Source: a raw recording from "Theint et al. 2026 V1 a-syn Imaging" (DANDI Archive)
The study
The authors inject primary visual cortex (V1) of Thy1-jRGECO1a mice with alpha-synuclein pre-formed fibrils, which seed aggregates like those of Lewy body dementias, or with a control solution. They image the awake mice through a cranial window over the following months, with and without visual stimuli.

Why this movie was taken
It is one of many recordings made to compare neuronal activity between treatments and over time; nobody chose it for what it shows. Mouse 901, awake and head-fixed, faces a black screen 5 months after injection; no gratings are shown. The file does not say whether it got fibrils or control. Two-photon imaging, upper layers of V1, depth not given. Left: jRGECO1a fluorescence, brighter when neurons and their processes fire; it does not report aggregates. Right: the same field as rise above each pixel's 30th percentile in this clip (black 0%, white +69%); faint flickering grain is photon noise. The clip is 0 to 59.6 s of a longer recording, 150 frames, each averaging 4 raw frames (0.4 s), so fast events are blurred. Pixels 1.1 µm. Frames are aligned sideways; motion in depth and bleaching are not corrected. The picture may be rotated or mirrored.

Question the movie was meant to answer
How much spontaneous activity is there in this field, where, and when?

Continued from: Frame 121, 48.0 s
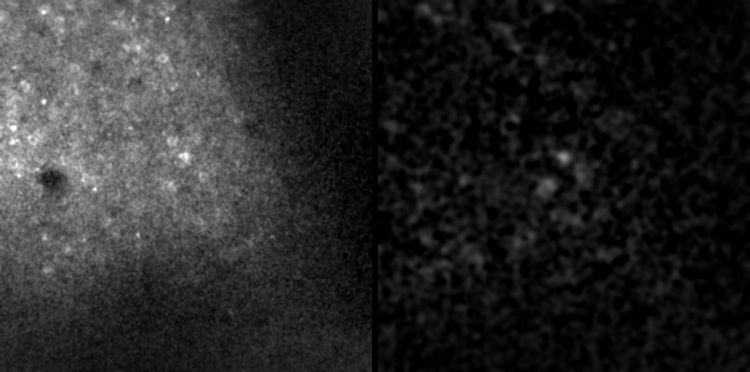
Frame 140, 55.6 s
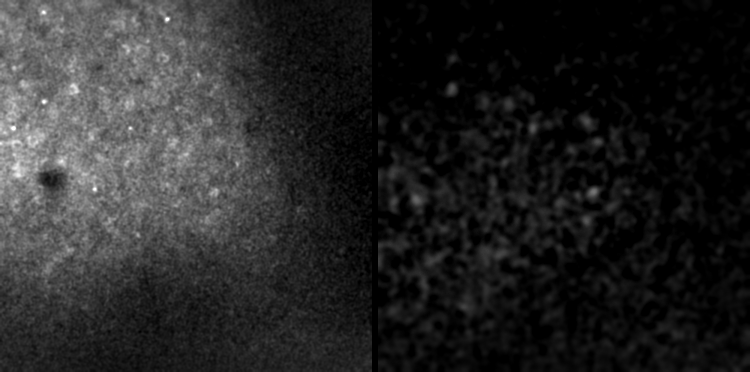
The ring-shaped soma near the top edge fires another strong burst, then single neurons take turns in a sparse network. By 49.2 s the mid-field cluster is gone and this soma reaches the top of the scale, its dark nucleus masked by the glow, much as at 44.4 s. It drops by half at 49.6 s, rises modestly again at 50.4 to 50.8 s and is at baseline by 51.6 s, while its ring outline persists. Calcium entry and clearance therefore explain its transients better than lost focus.

At 51.6 s a soma right of the vessel jumps from near baseline to about 50%, the only strong cell in the field, and decays over the next second. At 52.0 s an elongated mid-field body and a weaker body below the vessel join it. At 53.2 s a cell near the upper right of the lit tissue flares alone, and at 53.6 s another toward the lower right replaces it. From 54.0 to 55.2 s the field is nearly silent.

The neuropil stays close to baseline throughout, so these solitary bursts need no shared drive. At 55.6 s it begins to recover in the lower tissue but not the upper, as a few scattered somata rise weakly.

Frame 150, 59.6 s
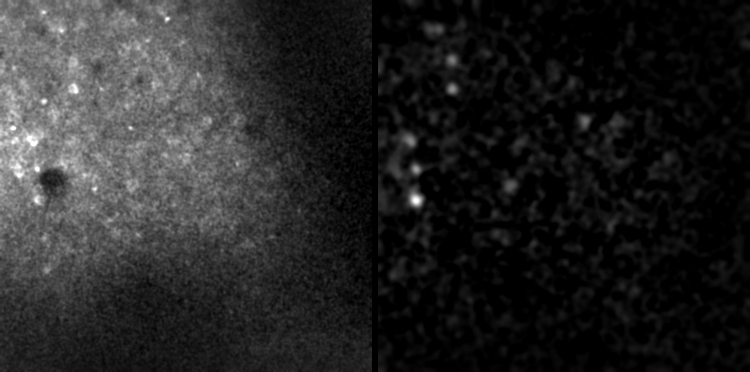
The network produces its widest co-active event of the clip, then ends by passing short bursts among small, changing groups. At 56.0 s about a dozen somata across the lit tissue rise together within 0.4 s, led by one in the lower mid-field, while the neuropil gains about 6%. Most have faded by 56.4 s, fitting a brief shared input that triggers short bursts. The crescent-shaped cell above the vessel stays up through 56.8 s, is almost back to baseline by 57.6 s and returns modestly from 58.8 s, fitting two spells of spiking. Between these, a cell right of centre dominates at 57.6 s, and somata on the vessel's upper rim and below it rise at 58.4 s.

By 59.6 s a soma at the vessel's lower rim, already rising at 58.8 s, is strongest. It gains while the neuropil dims slightly, so spiking is probable. Weaker rises nearby are less certain, because the vessel is wider than at 55.6 s, suggesting a small depth shift.

In this clip, spontaneous activity is sparse and scattered, with repeat participants and occasional co-active events that coincide with swings in the neuropil. Small movements leave the exact cell counts uncertain, and the pattern does not reveal the treatment.

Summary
In upper-layer V1 of an awake mouse, mostly pyramidal neurons exchange spikes; each burst lets in calcium, which jRGECO1a reports until it is cleared. With no gratings shown, activity probably reflects recurrent circuits and internal state.

The network fired sparsely, in small changing groups. Broader co-active events came around 7.6, 15.6, 24.0, 26.4–28.4, 30.0, 39.2–40.0 and, widest of all, 56.0 s, separated by near-silence (8.4–9.6, 29.2–29.6, 41.6–43.2, 54.0–55.2 s). From about 32 to 40 s a few neurons dominated: the ring-like soma just above the vessel (32.4–34.0 s), the crescent-shaped cell farther above it and the vessel-rim soma (38.8 s). A top-edge soma fired strongly at 44.4–44.8 and 49.2 s.

Many cells returned. The soma active at 0.0 and 4.4 s is probably the strong cell of 32.4 s, the cell with the trailing process at 15.6 s is probably the crescent-shaped one, and the rim soma of 38.8 s returns at 59.6 s.

The neuropil rose and fell by about 10% with these events. Fixed bright dots stayed constant on average, so lamp, detector or focus changes do not explain it; calcium in axons and dendrites probably does.

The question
The movie answers it largely. How much: sparse activity, on average about three somata standing out per 0.4 s sample, none in 19 of 150 samples, and 11 to 14 at 15.6, 39.6 and 56.0 s. Where: in scattered somata across the lit tissue, the strongest repeat participants lying near and above the vessel and at the top edge, over a neuropil that swings nearly together across the field; somata in the shaded margins are too dim to judge. When: throughout, in irregular bursts, with the longest sustained firing from 32 to 40 s.

Exact spike rates and cell identities remain unresolved, because the indicator is averaged over 0.4 s and small depth shifts (near 7.2, 15.6 and 18.4 s) may alter which cells are visible. One clip of unknown treatment cannot show any effect of fibrils.

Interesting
1. A few neurons fire repeatedly and strongly. Five positions supply about 30% of all active samples, and the crescent-shaped cell is active around 16–18, 30–34, 36–40, 56–57 and, weakly, 59.6 s. It could be unusually excitable or strongly driven. I am fairly sure of the repeats, not the cause. Track the cell across days with depth correction, then label aggregates and cell type afterwards.

2. That cell and the rim soma rise together at 37.6 and 38.8 s, and both are elevated at 59.6 s. Over the clip they co-vary (r about 0.5) more than in any time-shifted comparison, so shared input is plausible, but both follow the same slow swings and joint bursts are few, so confidence is low. Test them in the full recording, then use paired stimulation to look for a connection.

3. The neuropil tracks the number of active somata (rank correlation about 0.7; at most 0.23 after time shifts), and three other recordings of the study show the same link more weakly. In V1 of mice viewing gratings, neuropil fluctuations are coherent over at least 200 µm and depend on brain state (PMC5519560), so arousal or movement could drive these swings. I am fairly confident the swings are mostly neural, unsure of their source. Single-neuron bursts at 44.4 and 51.6 s occur without them. Record running and pupil size, with a calcium-insensitive reference fluorophore.

